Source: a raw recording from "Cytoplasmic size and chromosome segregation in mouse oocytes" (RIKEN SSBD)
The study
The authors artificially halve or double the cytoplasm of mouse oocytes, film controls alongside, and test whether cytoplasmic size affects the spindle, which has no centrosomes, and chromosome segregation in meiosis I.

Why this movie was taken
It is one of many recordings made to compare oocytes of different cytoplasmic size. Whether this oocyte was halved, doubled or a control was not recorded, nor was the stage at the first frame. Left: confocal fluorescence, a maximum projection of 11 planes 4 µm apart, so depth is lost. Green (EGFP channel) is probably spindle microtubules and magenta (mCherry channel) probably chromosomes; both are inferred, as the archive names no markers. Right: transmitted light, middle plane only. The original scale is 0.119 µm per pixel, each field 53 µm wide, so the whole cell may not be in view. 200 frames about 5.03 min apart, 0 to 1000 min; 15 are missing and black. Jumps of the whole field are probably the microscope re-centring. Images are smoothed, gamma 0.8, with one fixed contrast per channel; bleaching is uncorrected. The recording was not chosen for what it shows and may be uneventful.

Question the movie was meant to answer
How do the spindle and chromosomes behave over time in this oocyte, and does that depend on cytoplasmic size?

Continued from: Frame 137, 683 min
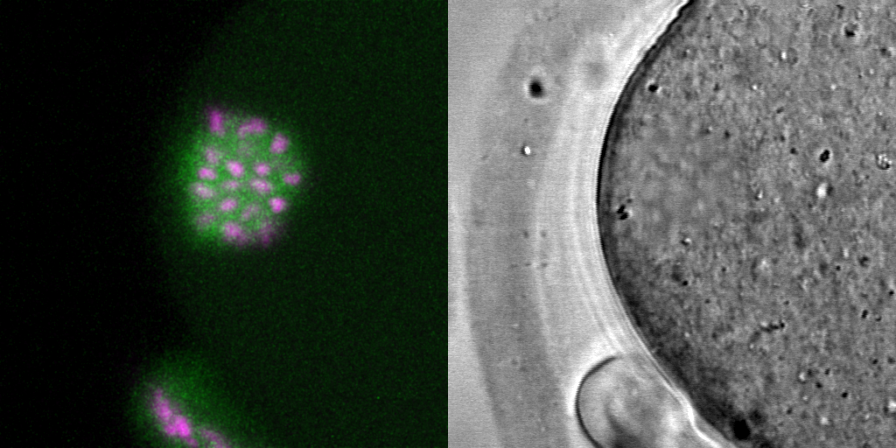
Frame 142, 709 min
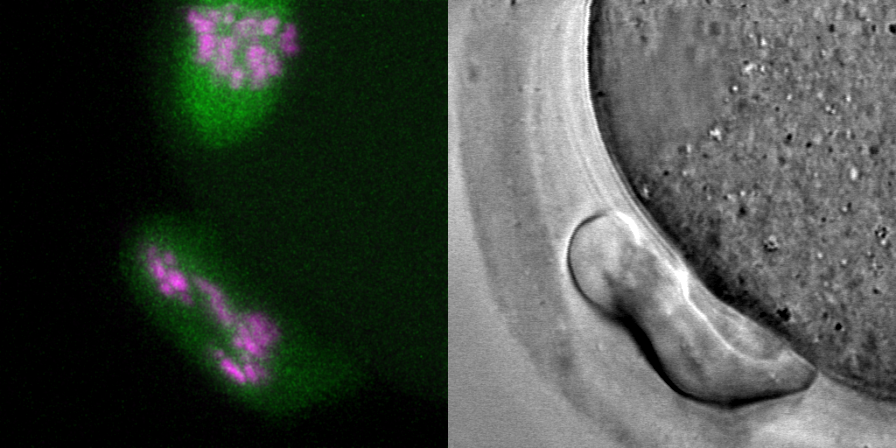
The egg remains in metaphase II, and its spindle pivots back toward side-on without segregating chromosomes. About 20 dyads still form a disc at 688 min; microtubules emerge on both flanks by 693 min, and by 704 min the spindle is a barrel about 23 µm long in projection, lying roughly along the cortex. Its belt looks thick because it is still oblique, so the true length is probably already greater than at 653 min, when a nearly side-on spindle measured about 22 µm. No sister sets move apart, as expected if Emi2 holds APC/C in check.

The polar body keeps nearly the same middle-plane outline and its distance from the chromosomes (21–22 µm) during this turn, so the spindle probably swings within the egg rather than with it. In other mouse eggs, actin-dependent streaming flows toward the cortex above the spindle (PMC8448345); such flow could nudge it while holding it there.

The polar body, now fully in view, is pinched in the middle. Its chromosomes lie in clumps and a strand spanning about 23 µm, across the constriction, amid diffuse microtubule marker. Without a spindle there, deformation or fragmentation seems likelier than organized division.

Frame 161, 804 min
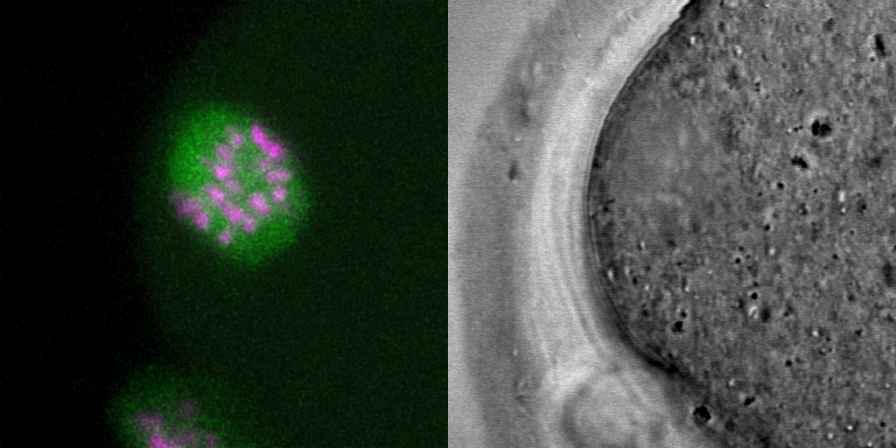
The egg stays in metaphase II, and its spindle passes through a side-on view and then turns partly end-on again without visible segregation. At 714 min its plate is under 5 µm thick, and the half-spindle in view is about 12 µm long, against about 11 µm at 653 min, so the spindle has probably grown slightly. It is mostly out of view from 719 to 764 min, but by 784–789 min its dyads form an open rosette, and by 804 min about 18–20 compact bodies fill a disc about 14 µm wide. The microtubule outline is then only about 17 by 19 µm, with flanks on two sides of the plate. No sister sets have separated about 150 min after alignment, as expected if Emi2 holds APC/C in check.

The chromosomes remain about 11–12 µm from the cell edge, within the granule-free subcortical zone. Cortical anchoring therefore seems to hold the spindle close while allowing it to turn, although whole-cell rolling could contribute.

The polar body's smaller lobe rounds up and a sharper boundary marks the constriction by 739–754 min. Chromosomes remain in both lobes without a spindle, favouring fragmentation or deformation over organized division; separation is not evident, and overlapping lobes could mimic a partition.

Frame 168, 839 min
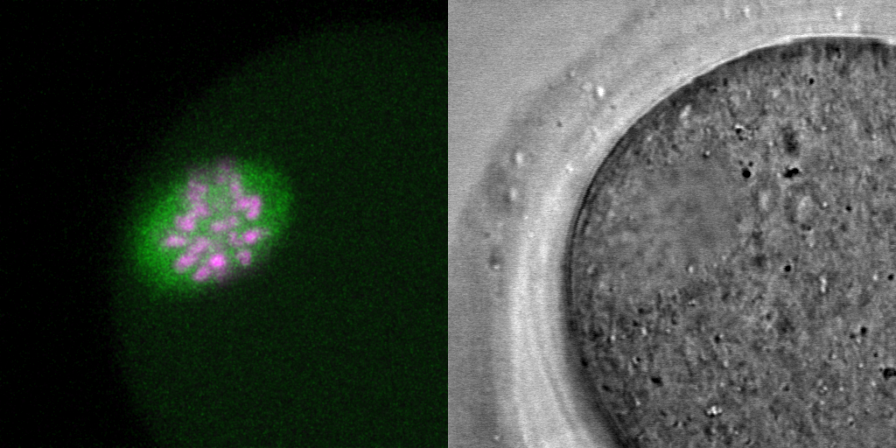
The egg is still in metaphase II, with its spindle pivoting and its chromosomes unseparated. At 804–809 min microtubules project from two sides of the dyad disc. By 829 min those flanks lie mostly over and under it, in an outline about 15–16 µm across with roughly 20 compact bodies, so the view is almost end-on. By 839 min microtubules project again, but along an axis turned by about 80–90°, and the outline is about 21 by 14 µm. The spindle has therefore probably swung through end-on, which simple rocking back and forth would not produce.

The chromosomes stay about 11 µm from the cell edge, while one pole now approaches it obliquely, so cortical retention still seems to permit turning. Actin-driven streaming could nudge the spindle; whole-cell rolling is also possible. Without sister separation, this turn gives no sign of activation or escape from the presumed Emi2 arrest.

The newly exposed edge fits a circle about 61–64 µm across, below the 70–80 µm usual for mouse oocytes (PMC4728387). However, one arc of a deformable cell can mislead, so this does not establish halved, doubled or control.

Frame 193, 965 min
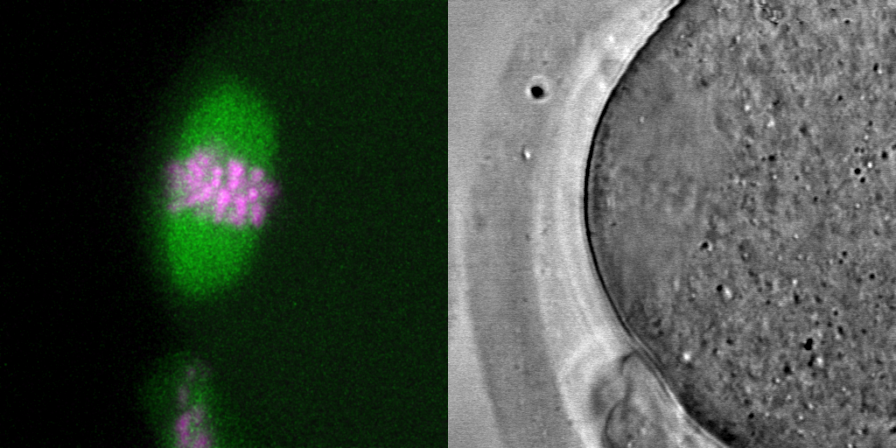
The egg remains arrested in metaphase II, while its spindle turns side-on and appears to have truly lengthened. Dyads still form an oblique disc at 859–879 min; by 905 min they cross the middle of a barrel about 26–27 µm long, a length nearly held through 965 min. At 653 min the spindle was only about 22 µm long with a belt almost as thin, so tilt alone does not easily explain the gain. The visible half-spindle of 12 µm at 714 min suggests gradual growth. Sliding and polymerization probably outpaced disassembly at the poles.

The plate is 4–5 µm thick at 905–925 min and about 7 µm at 965 min, with separate bodies resolved again. A tilt of only 10–15° would do this while barely shortening the barrel. No clear gap divides the plate into two sets, so there is no sign of anaphase II more than 300 min after alignment, consistent with Emi2 arrest.

The spindle stays roughly parallel to the cortex in its granule-free zone, chromosomes about 10 µm from the edge, but shuttles along it. Its distance from the polar body goes from about 26 to 21 µm by 920 min, out to 28 by 935 and in to 18 by 960, while its axis swings by about 20°, as a curved track predicts. The polar body keeps its place against marks in the surrounding coat, so it is not what slips. Actin flow is a possible driver; rotation of the egg inside the coat is another explanation.

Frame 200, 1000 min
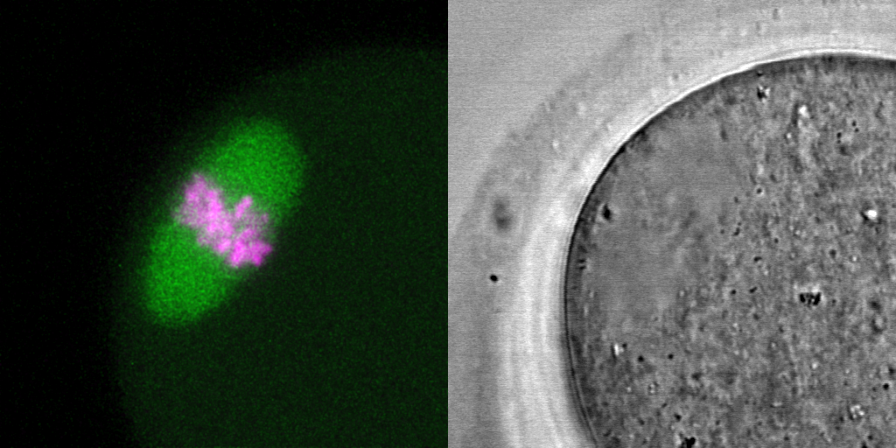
The egg ends the recording still in metaphase II, with its spindle on another swing along the cortex away from the polar body. The chromosomes and the nearest end of the polar body separate from about 20 to 27–28 µm by 990 min, after which the polar body leaves view. The spindle covered the same range in both directions between 905 and 965 min, so this is probably part of a back-and-forth motion rather than steady departure. Over the whole interval the spindle axis turns about 25°, following the curved cell edge, with chromosomes still about 10 µm from it. The polar body again holds its place against the surrounding coat, so its slippage does not explain the gap. Probably actin flow nudges the spindle while cortical attraction holds it close, although the egg turning inside its coat would look similar.

The spindle stays about 25–27 µm long, supporting a new, fairly stable length. The plate remains 6–7 µm thick, ragged but undivided, so about 350 min after alignment there is no anaphase II, consistent with Emi2 arrest.

The visible arc again fits a circle of about 63 µm, which one arc cannot turn into a reliable cell size. With the treatment unknown, this oocyte alone cannot show whether cytoplasmic size shaped its behaviour.

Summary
A mouse oocyte must halve its chromosomes without centrosomes while keeping nearly all its cytoplasm. This one began with its germinal vesicle intact, and the envelope broke down between 15 and 20 min. Bivalents were distinct by 60 min. Presumed microtubules grew among them into a ball, which became a side-on bipolar spindle by 271–291 min, probably through motor sorting. Homologues began to part at about 432 min and stood 18 µm apart by 437 min, presumably through APC/C and separase; spindle elongation carried the sets to 32–33 µm apart by 457 min, slowing as it went. Because the spindle lay parallel to the cortex, two bulges formed. By 477 min one had become the polar body while the other regressed. The waist then narrowed, and the microtubule bridge was broken by 523 min. The egg did not visibly decondense its chromosomes. It built a second bipolar spindle by 558 min, aligned its dyads by about 653 min, and held them unsegregated to 1000 min, consistent with Emi2-mediated metaphase II arrest.

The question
The movie answers this partly. It shows spindle and chromosome behaviour well: ball to bipolar spindle (60–291 min), anaphase I (432–457 min), polar body formation (462–523 min), and metaphase II alignment and arrest (653–1000 min). No lagging chromosomes were visible at 437–457 min, and the disc at 683–688 min holds about 18–20 bodies, consistent with a complete or nearly complete set of dyads. Overlap in projection prevents proof of euploidy. The movie does not answer whether size matters: treatment is unrecorded, and no labelled comparison cell is available. The arcs at 839 and 1000 min fit circles of about 61–64 µm, but in another recording that starts with two germinal vesicles, probably a fused oocyte, such arcs range from 52 to 81 µm, so they do not settle size. This oocyte shows a single germinal vesicle, which argues against fusion of two nucleated oocytes but not against added cytoplasm without a nucleus, halving or control.

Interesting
1. Anaphase began parallel to the cortex and raised two bulges (437–457 min), but only one became the polar body. This resembles spindle rotation in mouse meiosis II (PMC8448345), whereas meiosis I spindles normally migrate pole-first (PMC6168559). Small cortical differences may have been amplified until the spindle rotated. The bulges and their resolution are clear; the mechanism is a guess. Imaging F-actin and active Cdc42 and RhoA, with local inhibition at one bulge, would test it.

2. The metaphase II spindle measured about 22 µm when nearly side-on at 653 min but 26–27 µm from 905 min on; a half-spindle of intermediate length at 714 min suggests gradual growth. Microtubule turnover may shift during arrest, or the egg may be aging in culture. I am moderately sure, because tilt affects length. Three-dimensional length measurements, tubulin photoactivation and a comparison with unimaged eggs would test it.

3. The arrested spindle repeatedly turned, probably through end-on (804–839 min), and shuttled 7–10 µm back and forth along the cortex (905–990 min), while its chromosomes stayed about 10 µm from the edge. The polar body kept its place in the surrounding coat, so its slippage does not explain the shuttling. Retention may permit movement under actin-driven streaming. The motion is fairly certain, but turning of the whole egg could contribute. Tracking cortical marks and granules at short intervals, with and without Arp2/3 inhibition, would separate these.

